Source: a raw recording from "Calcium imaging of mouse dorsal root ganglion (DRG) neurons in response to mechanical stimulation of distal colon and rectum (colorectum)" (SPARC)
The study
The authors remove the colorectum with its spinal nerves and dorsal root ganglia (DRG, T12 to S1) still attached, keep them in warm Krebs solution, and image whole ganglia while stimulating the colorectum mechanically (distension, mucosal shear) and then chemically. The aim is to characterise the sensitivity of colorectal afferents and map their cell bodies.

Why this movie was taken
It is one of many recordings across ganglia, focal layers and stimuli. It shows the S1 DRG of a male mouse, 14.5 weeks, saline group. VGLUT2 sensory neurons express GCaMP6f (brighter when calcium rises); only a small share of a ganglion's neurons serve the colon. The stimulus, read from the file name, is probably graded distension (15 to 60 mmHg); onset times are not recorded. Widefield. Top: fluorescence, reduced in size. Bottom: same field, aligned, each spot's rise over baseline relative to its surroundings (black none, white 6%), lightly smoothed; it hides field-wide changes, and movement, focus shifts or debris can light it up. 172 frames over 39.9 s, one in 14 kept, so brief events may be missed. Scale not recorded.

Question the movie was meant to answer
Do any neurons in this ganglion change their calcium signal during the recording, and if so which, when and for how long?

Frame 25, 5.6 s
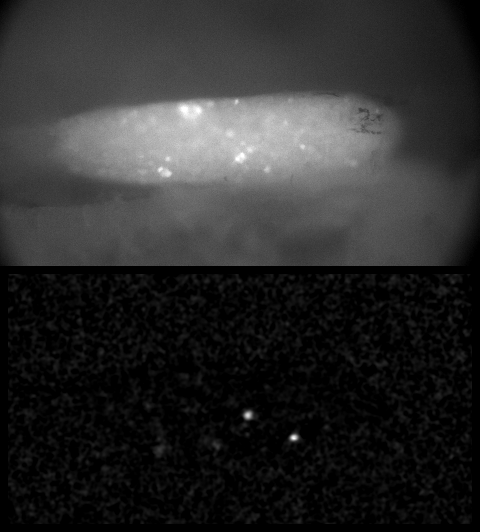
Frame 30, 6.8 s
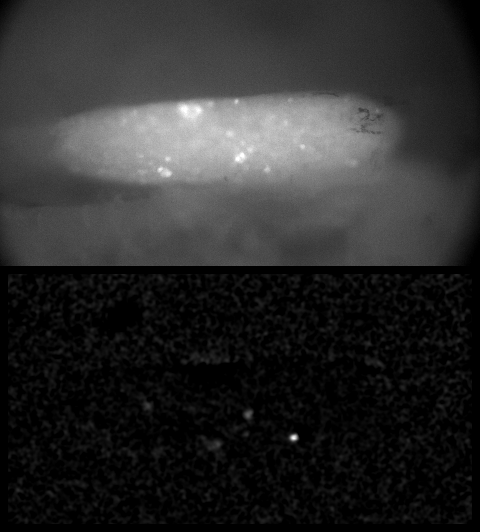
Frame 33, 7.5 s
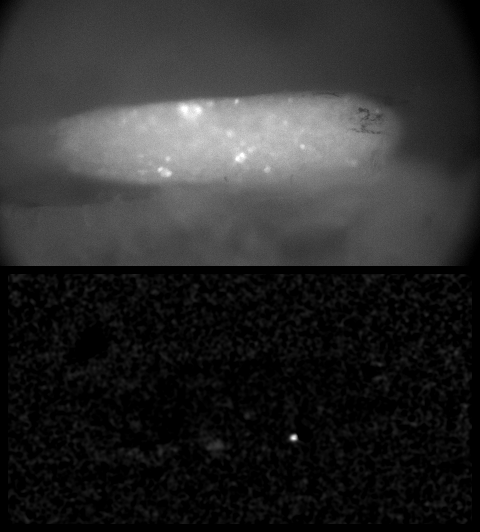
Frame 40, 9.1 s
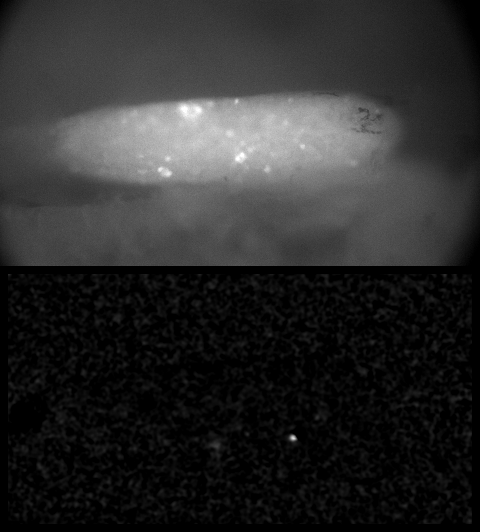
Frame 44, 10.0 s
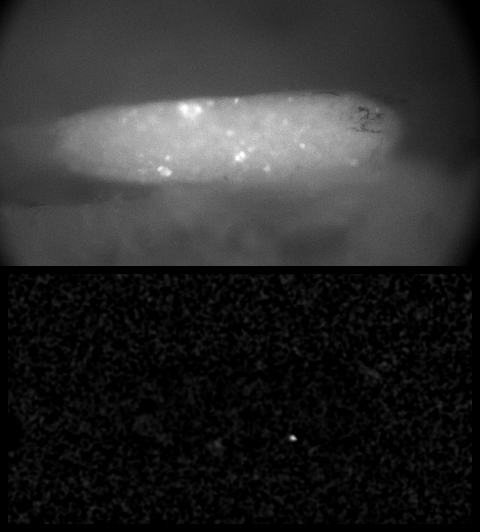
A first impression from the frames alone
Response size falls over the first three putative steps, then is largest at the last. Seen: the soma is bright near 4.4 s, moderate near 11.9 s and faint at 17.3 to 19.1 s, then shows its strongest and longest load at 23.6 to 29.9 s. Ganglion displacement seems to grow from step to step, so the response does not follow stimulus size. Inference: a low-threshold input may fatigue with repetition while a second, high-threshold input is recruited only at the largest stretch. Spontaneous bursts that happen to fall near the steps could also produce this pattern. A single neuron with a fatiguing and a high-threshold component would not fit a simple low- or high-threshold class.

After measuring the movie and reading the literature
Gut-sensing neuron's uneven responses to rising pressure
One sensory nerve cell answered four apparent rises in colon pressure, least on the third and most on the fourth, but the full pattern was absent from two other recordings of the same cell, which also fired at times with no apparent pressure step.

What could not be tested comes first: pressure is not logged, equal steps were not repeated within a recording, and no no-distension control exists among the movies. A cause for the pattern is therefore not shown.

The pattern itself is real in this recording. In the re-aligned fluorescence, cell E peaks at 7.9, 6.9, 4.2 and 9.1% in four bouts, with integrals 0.23, 0.16, 0.06 and 0.35, far outside noise. It survives changes of region size, omission of alignment or surround, and 0.5-s shifts of the step grid; 59 static spots vary by 1.5% or less. The drop from the first to the second response vanishes once the pre-step level is subtracted, because the cell was already bursting before step 1. A weak third and strong fourth response remain. Steps are inferred from ganglion jumps about 6.5 s apart that match the laboratory's 5-s protocol.

The same cell appears in all five other movies opened. In 3 of 3 distension movies its rises follow the inferred steps (p = 0.012, 0.035, 0.006). The full order appears in 1 of 3. The others give integrals of 0.31, 0.63, 0.49, 0.40 and 0.19, 0.38, 0.11, 0.39. The cell also fires with no inferred step in 2 of 3 distension movies, and late in 2 of 3 shear movies whose stimulus timing is unknown.

The simplest account is a distension-sensitive neuron with activity of its own outside steps, so that a single ascending series is a poor guide to its coding. It needs no second, high-threshold input. Lyr1_1, where the fourth peak is lower than the second and third, counts against that input but does not rule it out, because fluorescence stayed raised between steps and the focal layer differs.

Evidence against my reading: the fourth increment above the preceding level exceeds the third in 3 of 3 movies, and a dip at step 3 appears in 2 of 3, so some regularity may remain. I had favoured gut contraction as the hidden variable. The test went mostly against it: movement tracks off-step drive in 2 of 6 movies, both shear, and none of the distension ones, and E often bursts almost alone. It is now a rival.

By the source paper's rule, a cell that responds at all four pressures would be low-threshold, which fits E in lyr1_1 and here; lyr3_2 is unclear. The nearest opened paper, from the same laboratory, prefers transients to magnitude. What is left as new is one cell, in one ganglion of one mouse, whose step order changes between recordings. That is a caution on method more than a biological finding.

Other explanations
1. Fatiguing low-threshold plus high-threshold input recruited at the largest stretch (first reader), about 10%. For: main-movie order; fourth increment above third in 3 of 3. Against: full order in 1 of 3; in lyr1_1 the fourth peak and integral are below the second and third, though fluorescence had not returned to baseline and the focal layer differs, so this is evidence against, not disproof. One soma signal cannot separate two inputs.
2. Gut-wall contraction or tone sets response size, about 15%. For: low-threshold muscular afferents are known to answer contraction; movement coupling in 2 of 3 shear movies. Against: none in 3 of 3 distension movies; E often bursts nearly alone.
3. Carry-over from earlier activity: indicator saturation or incomplete decay before the next step, about 10%. For: steps 2-4 of lyr1_1 and step 2 of lyr3_2 start from a raised level. Against: in the main movie steps 2-4 start near zero.
4. Purely spontaneous bursts meeting steps by chance, about 3%. Against: shift tests.
5. Focus or motion, about 1%. Against: static spots, ROI tests, compact soma in difference images.
6. Step pressures not ascending, about 1%. Not testable; displacement grows across steps.

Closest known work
Nearest: PMC6513768 (opened, selected passages), same laboratory, preparation and stimulus; S1 cells include 34.8% low-threshold muscular and no muscular-mucosal cells; it prefers transients to fluorescence magnitude because magnitude varies between cells. Left as new: only that one cell's step order changes between its own recordings.
E also fires in all 3 shear movies, which by these criteria could make it muscular-mucosal, a class that paper found absent from S1; shear timing is unlogged and E fires off-stimulus, so I do not assign it.
PMC6288476 (opened, selected passages): review; low-threshold muscular afferents have a wide dynamic range and respond to contraction. Differs: no step-order variability in passages read.
PMC3791392 (opened, selected passages): maintained stretch gives ongoing discharge of spinal afferent endings in mouse colon with muscle paralysed. Differs: endings, fixed stretch.
PMC5298880 (opened, selected passages): irregular spontaneous firing in human rectal nerves. Differs: multiunit, human.
PMC7991386 (opened): source paper, as above.

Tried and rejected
Processing as cause: the bottom panel's smoothing and baseline projection were avoided by measuring the top panel; the order survives three ROI sizes, no surround, no alignment and step-grid shifts. One frame in 14 (0.23 s) cannot create bouts lasting 2-7 s, but can hide single transients and exact onsets. Eight-bit clipping, static-spot motion and pure chance were rejected. Leak correction keeps the summed order. Gut contraction as general cause not supported. Literature searches showed no report of this pattern in titles or openings. T13, L6, L2 movies were not opened: the five-movie limit was spent on the same ganglion.

